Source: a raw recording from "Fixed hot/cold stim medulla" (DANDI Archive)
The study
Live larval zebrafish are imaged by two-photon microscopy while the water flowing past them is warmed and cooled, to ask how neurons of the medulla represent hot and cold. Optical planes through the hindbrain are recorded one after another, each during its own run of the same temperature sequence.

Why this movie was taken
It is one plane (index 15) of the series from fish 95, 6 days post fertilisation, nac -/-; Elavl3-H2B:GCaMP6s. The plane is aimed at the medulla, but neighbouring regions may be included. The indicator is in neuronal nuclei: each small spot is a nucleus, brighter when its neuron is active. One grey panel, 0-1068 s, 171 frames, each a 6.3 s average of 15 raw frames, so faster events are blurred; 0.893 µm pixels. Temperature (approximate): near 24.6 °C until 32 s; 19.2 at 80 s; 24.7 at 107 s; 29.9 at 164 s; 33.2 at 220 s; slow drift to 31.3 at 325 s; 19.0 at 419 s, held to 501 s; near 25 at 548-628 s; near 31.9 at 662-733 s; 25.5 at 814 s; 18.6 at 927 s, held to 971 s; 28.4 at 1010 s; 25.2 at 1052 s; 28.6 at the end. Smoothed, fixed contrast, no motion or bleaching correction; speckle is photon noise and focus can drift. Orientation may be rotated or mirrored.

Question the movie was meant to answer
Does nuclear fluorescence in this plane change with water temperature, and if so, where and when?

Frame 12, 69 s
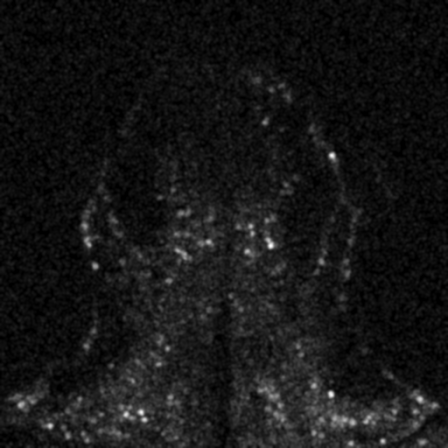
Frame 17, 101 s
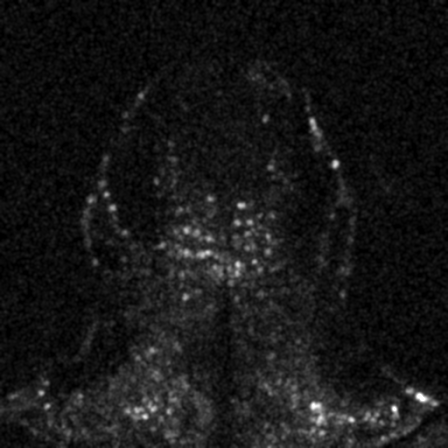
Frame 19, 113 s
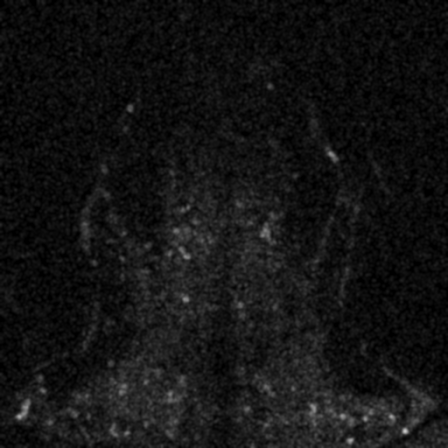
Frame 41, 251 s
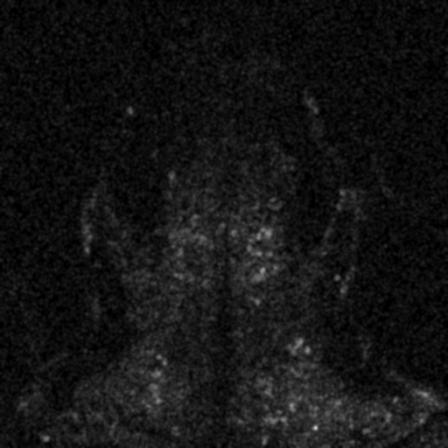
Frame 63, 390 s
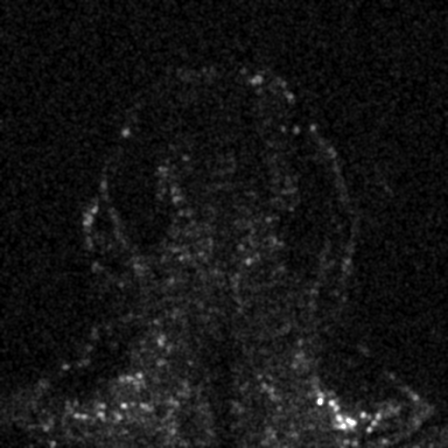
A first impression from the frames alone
The same flank neurons appear in all three cold periods and go dark early in the first and last rewarmings. Seen: a close pair with several nuclei strung along the tissue edge appears at closely matching positions at 69-88 s, 396-452 s and 911-974 s. Members are partly visible by about 23 °C during the second cooling and strongest near 19-20 °C. They are lost at the start of the first rewarming and within about 12 s of the third. Inference: the repeated constellation fits a cold-driven population whose nuclear calcium builds over seconds. Cooling also shifts the plane in a repeatable way, so depth could contribute. Nuclei at similar places at 804-823 s, near 25-26 °C, could mean cooling-rate input or the same depth reached in warmer water.

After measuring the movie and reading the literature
Cold water brightens hindbrain flank, partly through focus drift
In one young zebrafish, spots at the edge of the hindbrain reappear each time the water is cooled (8 of 14 tracked spots at least doubled in all three cold periods), but cooling also shifts the focus, so for each single neuron it is not settled how much is activity.

The deciding tests, a z-stack and a calcium-independent nuclear marker, are not available, and the best substitute, matching frames by the outer rim, gave mixed results. So the recurrence is seen; its cause is partly untested.

Seen: nuclei along the hindbrain flank stand out in all three cold periods. About 60% of 61 left-flank spots from the last cold period recur in each of the first two, against 6-7% by chance and 10-16% in hot or rewarmed frames. Of the 14 spots of the described group, 8 at least double in every cold period. After correction for local brightness the group rises three- to fourfold over neutral. It is lost within about 13-25 s of the first and third rewarmings, but in the second period it fades while the water is still cold. The other flank was not weaker before the brightness jump at 685 s.

Focus explains much of this. The imaged level moves with temperature history. With cold-like focus at neutral temperature, 40-64% of the flank spots and 7 of 14 group members are already visible. Rim similarity alone explains 73-82% of the variation in flank contrast, and in period 3 the group is equally strong at equal rim similarity going in and coming out.

Focus probably does not explain all. In planes 12 and 13 of the same fish, recorded separately without the jump, mean flank fluorescence roughly doubles at the first two cold points and rises less at the third. An area mean depends little on which nuclei are sharp. Against rim-matched neutral frames, spots chosen in another cold period are 1.7-2.2 times brighter and the tissue between them 1.3-1.55 times, while a streak outside the brain changes little. Yet spots chosen in neutral frames rise no more than the tissue between them, and in plane 12 the spots of the same flank show no rise in the second cold period. Much of the rise may therefore be unspecific.

The processing did not create the recurrence: 6.3 s averaging and smoothing blur, and saturation and the jump distort period 3 only. Recording a single plane without depth correction could create much of the appearing and disappearing.

Outside this fish, fish 90 shows it in two of three periods and fish 76 is untestable. Leyden et al. 2022 already report a cooling-induced hindbrain calcium surge with thermal z-drift; what remains is a milder, localised recurrence in one fish. Cold versus cooling rate, cell type and region are untested.

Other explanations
1. Focus shift only (about 20% for the flank rise, about 40-45% for the named group): explains recurrence, loss on rewarming and the equal in-and-out values; does not readily explain the area-mean rise in planes 12 and 13.
2. Non-specific cold effect (indicator brightness or kinetics, or a broad cold calcium rise): supported in part, because off-nucleus flank rises 30-55%, rim spots 49-75%, and neutral-picked spots only as much as background. It could be most of the flank rise; thermosensory drive is not shown.
3. Cooling-rate rather than steady-cold coding: fading in the plane-15 hold and partial presence at 25.5 °C during cooling fit; rate betas are -0.05, 0.13, 0.17, and the group contrast does not fade in planes 13 and 12 (1.78 to 1.94; 2.40 to 3.27). Cannot tell.
4. Brightness jump or display scaling (under 5%): recurrence in cold 1 and 2 precedes it.
5. Movement-related activity: not recorded, untested.

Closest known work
PMC8996001 (opened): Leyden et al. 2022. Same: 5-7 day larvae, nuclear GCaMP6s, two-photon, a calcium surge in pretectum and hindbrain on cooling, and z-drift (their estimate 3.45 µm per °C for their aluminium stage). Different: cooling to 11 °C as anaesthesia, a broad surge. Left as new here: recurrence of the same flank positions over three mild cycles to about 18-19 °C, in one fish.
PMC5025543 (opened): an 18 °C cold stressor; passages read concern behaviour and physiology, no neural imaging.
PMC13121368 (opened): acoustic activity mapping; only cites a preoptic role in temperature navigation.
PMC6078800 (tried): not in the open collection, not read.

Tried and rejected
Silhouette depth index: noise in plane 15, usable in planes 12 and 13. Rim similarity as pure depth: rejected, rim spots brighten in cold. Cross-plane matching gave cold/warm flank ratios of 1.26-2.05 but mixes display scales and the 685 s jump, so it is not relied on; same-movie ratios are 1.38-1.49. Rate regression: inconclusive. Fish 76: large whole-brain brightness changes, early frames do not match. Adaptation: plane 15 only in the group measure; broader picks give 0.58 to 0.41, 0.53 to 0.51, 0.79 to 0.47 (planes 15, 13, 12).

